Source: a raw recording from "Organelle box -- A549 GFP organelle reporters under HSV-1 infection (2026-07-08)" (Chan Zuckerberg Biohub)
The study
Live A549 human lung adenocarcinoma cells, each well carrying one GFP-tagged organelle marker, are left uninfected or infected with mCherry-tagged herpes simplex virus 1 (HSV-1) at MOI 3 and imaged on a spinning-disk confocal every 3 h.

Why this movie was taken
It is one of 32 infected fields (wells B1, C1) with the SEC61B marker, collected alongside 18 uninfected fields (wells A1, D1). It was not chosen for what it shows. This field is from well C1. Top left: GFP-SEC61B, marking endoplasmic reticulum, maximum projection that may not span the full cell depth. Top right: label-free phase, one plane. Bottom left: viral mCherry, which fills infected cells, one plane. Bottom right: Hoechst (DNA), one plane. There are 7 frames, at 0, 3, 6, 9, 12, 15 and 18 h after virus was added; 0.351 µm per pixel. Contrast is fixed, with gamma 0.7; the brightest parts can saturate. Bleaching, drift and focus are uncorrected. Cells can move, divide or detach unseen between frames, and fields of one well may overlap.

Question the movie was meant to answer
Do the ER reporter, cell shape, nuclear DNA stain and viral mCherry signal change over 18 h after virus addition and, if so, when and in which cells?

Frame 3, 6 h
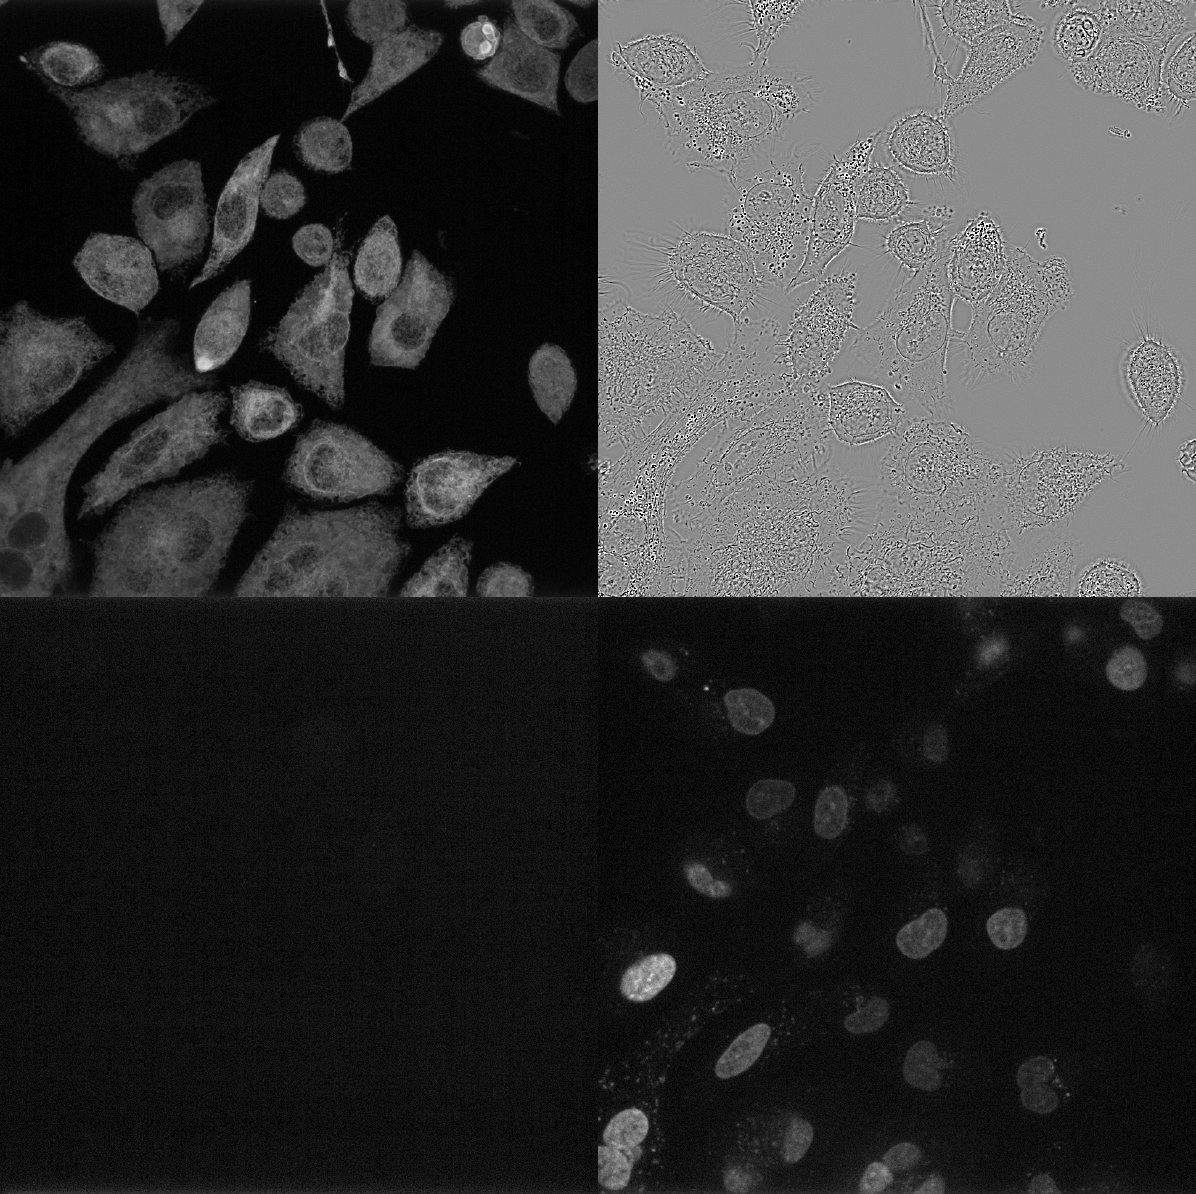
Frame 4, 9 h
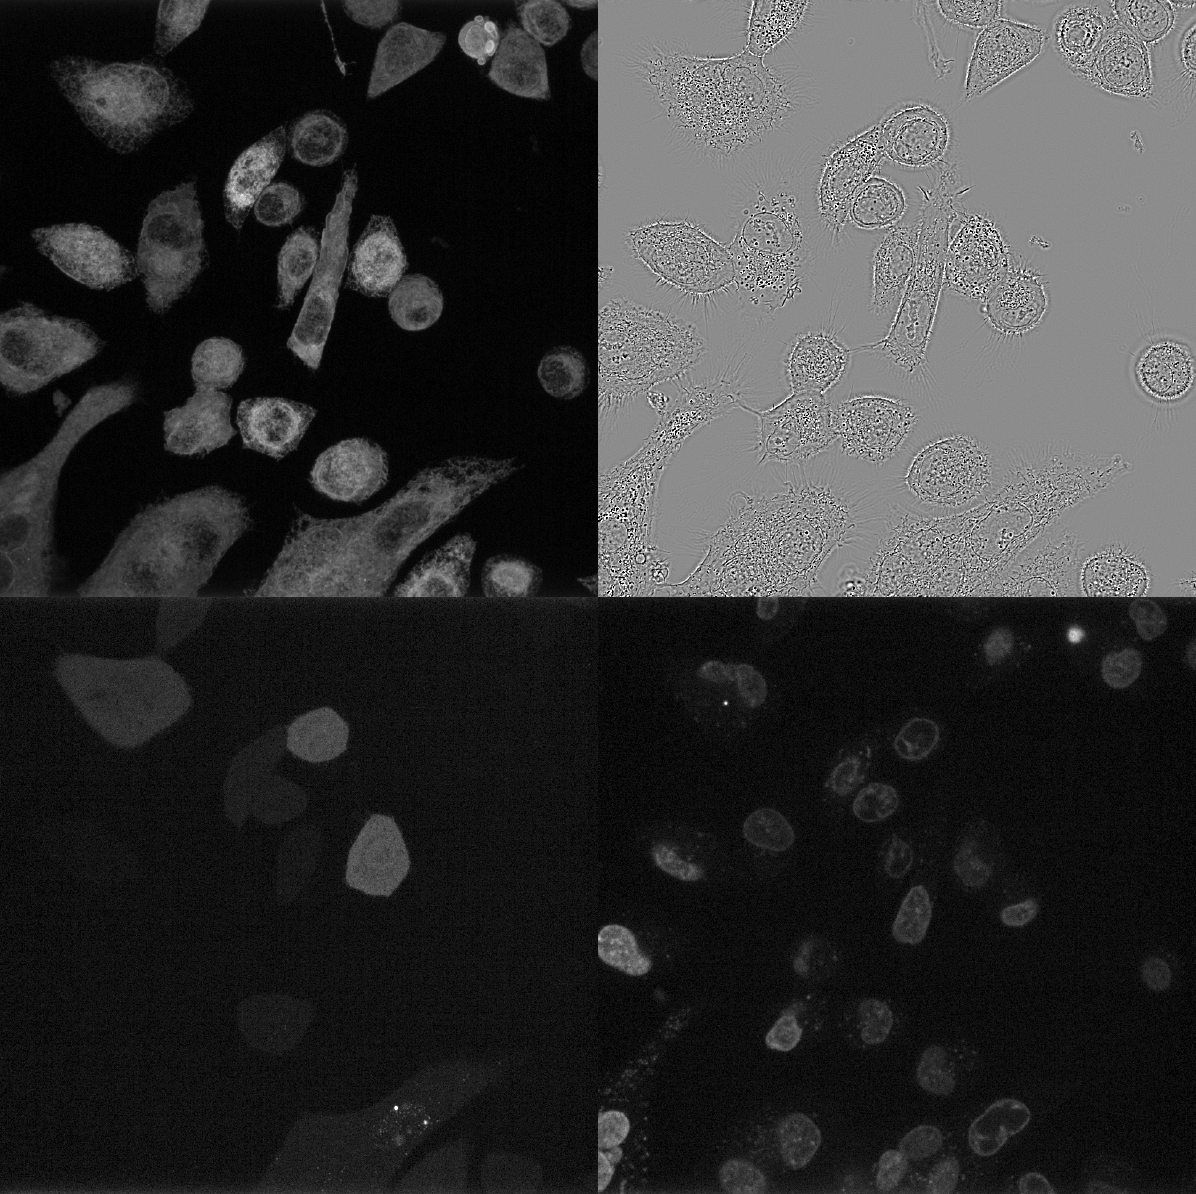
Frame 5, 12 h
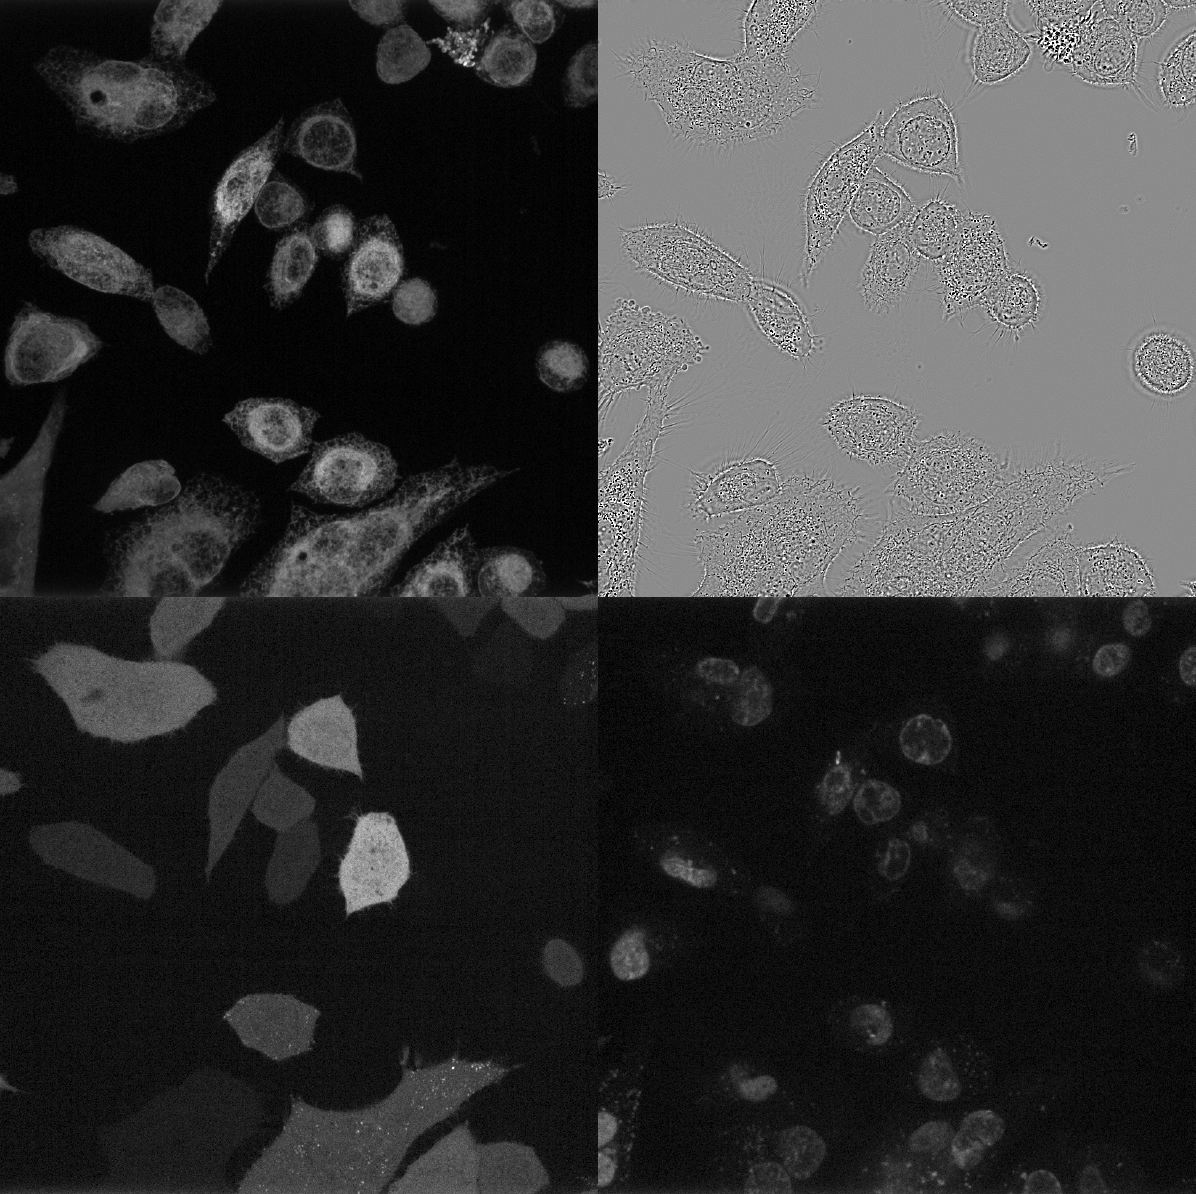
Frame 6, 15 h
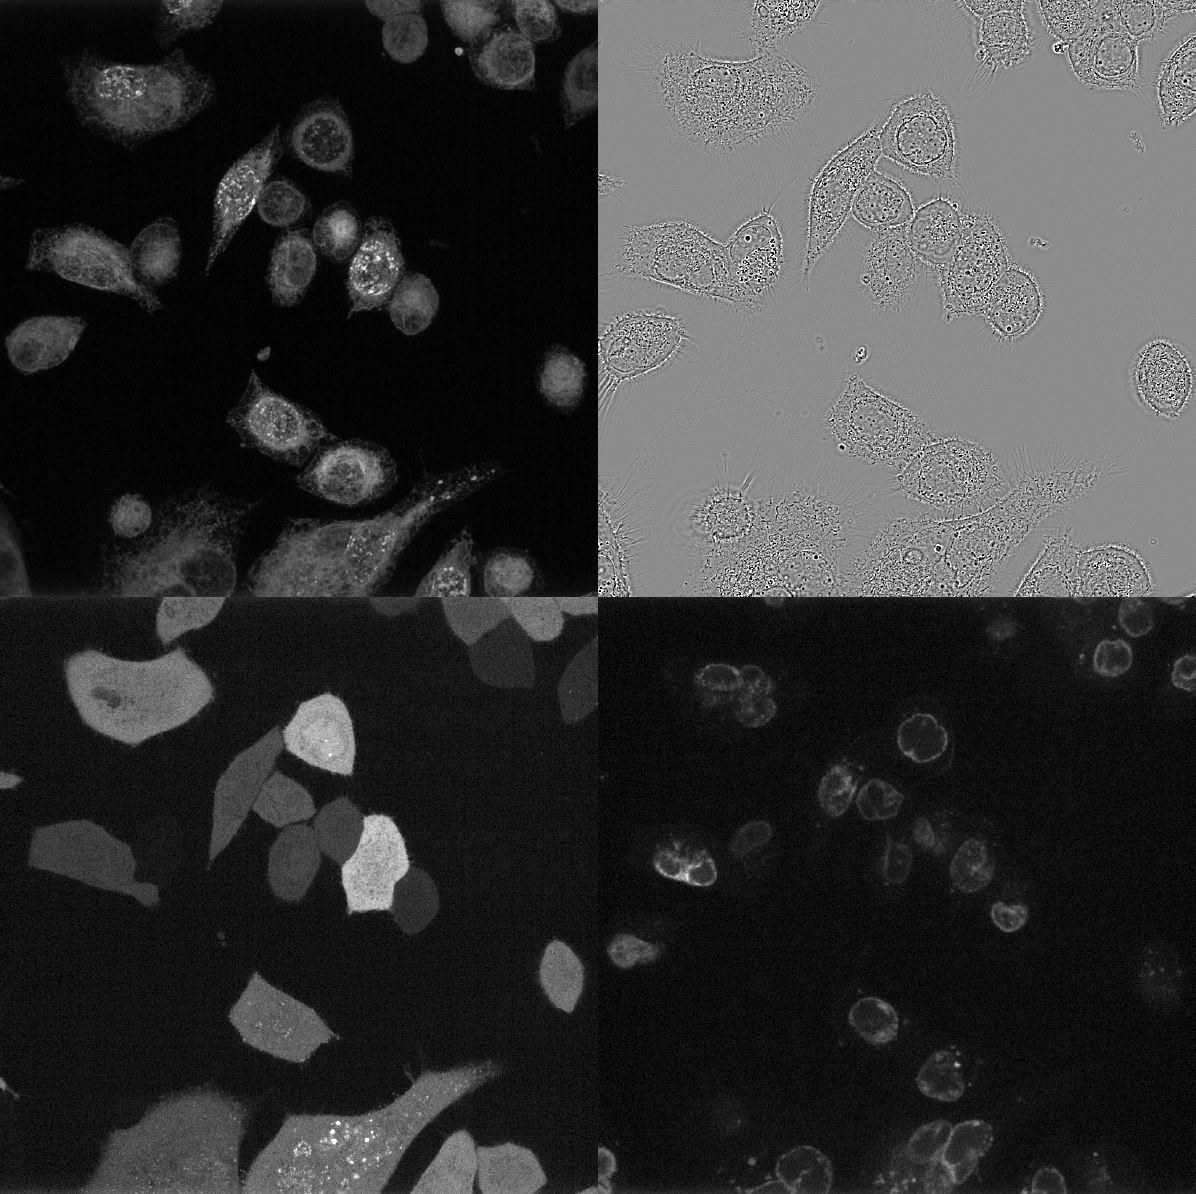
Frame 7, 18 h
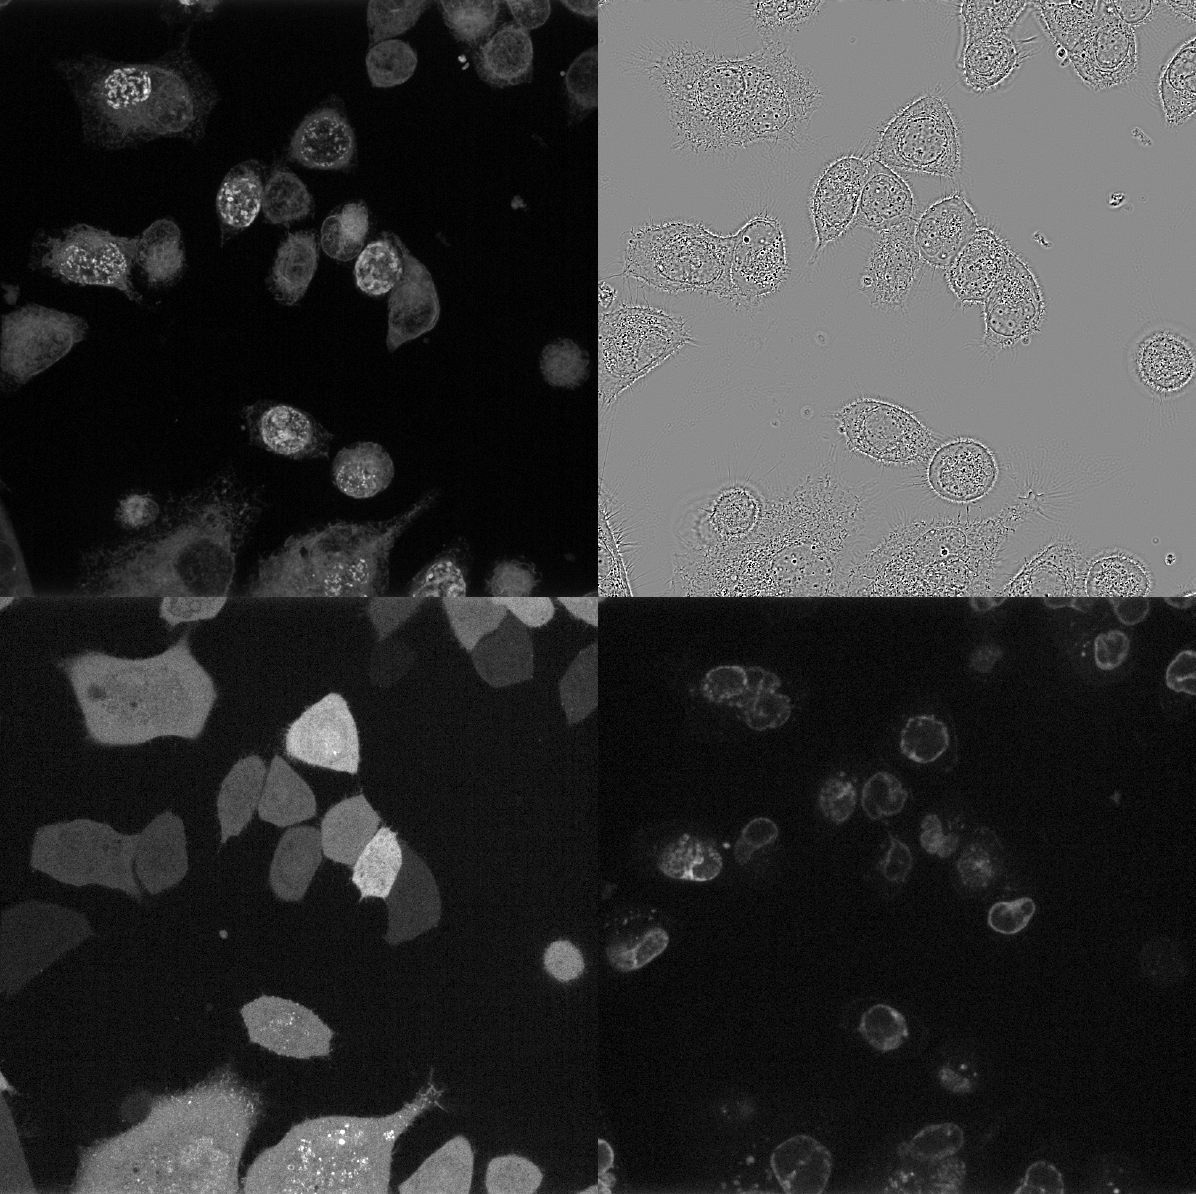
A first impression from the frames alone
SEC61B moves from a smooth nuclear rim to coarse puncta over the nucleus in a late, switch-like step. Until 12 h the nucleus is a SEC61B-poor area with a rim. At 15 h several nuclei carry bright puncta, which coarsen by 18 h, while peripheral mesh persists in spread cells, so cell rounding alone does not explain them. Uninfected fields do not show this. The translocon marker may be entering nuclear-envelope invaginations or duplicated membranes during capsid egress, or collecting in ER clusters over the nucleus. The puncta appear over nuclei that are often already hollow in Hoechst, which suggests an order of chromatin margination followed by membrane remodelling. The maximum projection cannot tell inside from above the nucleus.

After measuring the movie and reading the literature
ER marker clusters at some herpes-infected nuclei
Late in herpes simplex infection, a green marker of the endoplasmic reticulum gathers into bright dots within the outline of some nuclei (at least 19 of 146 counted at 18 h in four infected fields, none in two uninfected fields), but whether the dots lie inside or on the nucleus is not known.

What could not be tested comes first: with no z-stack, lamin or capsid marker, unrelated GFP or egress mutant, neither the depth of the dots nor their cause was tested.

Herpes simplex virus builds capsids in the nucleus and must pass them through the nuclear envelope, which is continuous with the endoplasmic reticulum. Here the ER marker SEC61B changes late in infection. Through 12 h in the main field it forms mesh and a nuclear rim; at 15 h several nuclei carry bright dots, which look coarser at 18 h.

The observation holds. A strict count over four infected fields from two wells finds 0 of 573 nucleus-frames at 0-9 h, then 1 of 145, 14 of 145 and 19 of 146 at 12, 15 and 18 h. Two uninfected fields give 0 of 609. All three further infected fields repeat it, C_1_14 only at 18 h. Most counted infected nuclei do not show it. Spot density falls from about 0.17 inside the Hoechst edge to 0.01-0.02 outside, although nuclei were chosen for inside spots. Spot share rose without more total GFP in 3 of 4 boxed cells, but not in the kite-shaped cell. "Switch-like" is not shown: two cells rose over two intervals.

Against an intranuclear reading, spots favour the nuclear edge and show no Hoechst exclusion. Field-wide enrichment over nuclei is modest.

In four displayed two-nucleus cells, neighbouring nuclei differed in timing. I selected these because they differed. One pair looked like separate cells at 9 h, so fusion of cells at different infection stages may explain it. One B_1_9 nucleus was hollow hours before its dots; across nuclei margination did not predict them (p = 0.90), with a poor score.

Could the processing have made this? Projection cannot explain its absence in uninfected fields processed the same way, but it can place surface ER over a nucleus, and changes in cell height were not measured. Gamma was inverted before measuring; saturation is negligible. Three-hour sampling can make a gradual change look abrupt.

The best reading, inferred, is remodelled nuclear envelope; clustered surface ER is the main rival. There is no source paper and the record gives no result. The nearest opened paper reports VAPA puncta and tubules through KSHV nuclei; HSV-1 nuclear-membrane folds are known with Us3 deletion, ESCRT-III or DDX3X depletion. What is left as new is SEC61B doing this in live HSV-1-infected A549 cells, with its timing. The search covers titles and abstracts only. The virus's full genotype is not given, so an egress-altering mutation is possible. The archive's 3D stacks would settle position first.

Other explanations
1. Clustered perinuclear ER or outer nuclear membrane on the nuclear surface (about 29%). For: the projection cannot exclude it; edge-enriched spots; no Hoechst exclusion. Against: density drops at the Hoechst outline; one nucleus of an apparent shared cytoplasm can be affected alone.
2. Aggregated or mislocalised SEC61B-GFP that is not membrane (about 8%). For: very bright compact dots. Against: ribbon and rim-following forms, by eye. Not excluded.
3. Cell rounding, death or projection depth (about 2%). Against: seen in flat spread cells; many rounded infected cells have none; the few rounded uninfected cells show large blobs, by eye. Not matched quantitatively.
4. Bleed-through, display or saturation (under 1%). Against: checks.
For the nucleus-by-nucleus timing alone: cell fusion joining nuclei of different infection age, overlapping cells, or a nucleus lying outside the projected depth. The B_1_9 central pair were separate-looking cells at 9 h and share an outline at 12 h, so different infection age is a strong rival there.

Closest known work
Nearest: PMC12548478 (opened, passages): in KSHV reactivation the ER protein VAPA turns from dim nuclear puncta to bright puncta and tubules through the nucleus, with nucleoplasmic reticulum by EM. Same: late ER-membrane-protein puncta over nuclei. Differs: another herpesvirus, 72-96 h, fixed cells, not SEC61B. Left as new: SEC61B, HSV-1, and its timing in live cells.
PMC6107581 (opened, passages): HSV-1; CHMP4B-EGFP puncta at the nuclear rim associate with lamin A/C but not calnexin; UL34/lamin puncta and inner-membrane invaginations after ESCRT-III depletion. Differs: fixed HeLa; the ER marker did not join.
PMC6681629 (opened, passages): Us3-deleted HSV-1 gives folds and invaginations of nuclear membranes by EM. Differs: mutant virus, no ER marker.
PMC9892522 (opened, passages): virions in nuclear herniations after DDX3X depletion in HSV-1. Differs: depletion, EM.
PMC6406291 (opened, passages): VAPB, an ER tail-anchored protein, in the nuclear membrane with pUL34 in HSV-1. Differs: no Sec61 match found.
PMC4181793 (search abstract only): herpesvirus-induced nucleoplasmic reticulum stated as known.
PMC8673650 (search abstract only): HSV-1 chromatin margination and capsid access to the envelope.
PMC6080407 (opened, no search-term match) and PMC11045090 (opened, no Sec61 match): not the same finding.

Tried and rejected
A spot-pixel threshold that was too low counted ordinary ER mesh as puncta and was replaced by a spot count. The first radial profile included weakly spotted nuclei and was replaced by the strict set, whose inside density is partly circular because nuclei were selected for inside spots. Hoechst-GFP exclusion gave nothing and was not validated on a known positive, so it decides nothing. The Hoechst centre/rim ratio was 1.43 and 1.38, above 1 even where nuclei look hollow, so the margination comparison is weak. "Switch-like" is rejected as a measured claim: frames are 3 h apart and two boxed cells rose over two intervals. A first run printed nothing. No call remained for further tests at resubmission; the changes are to counts, wording and probabilities.

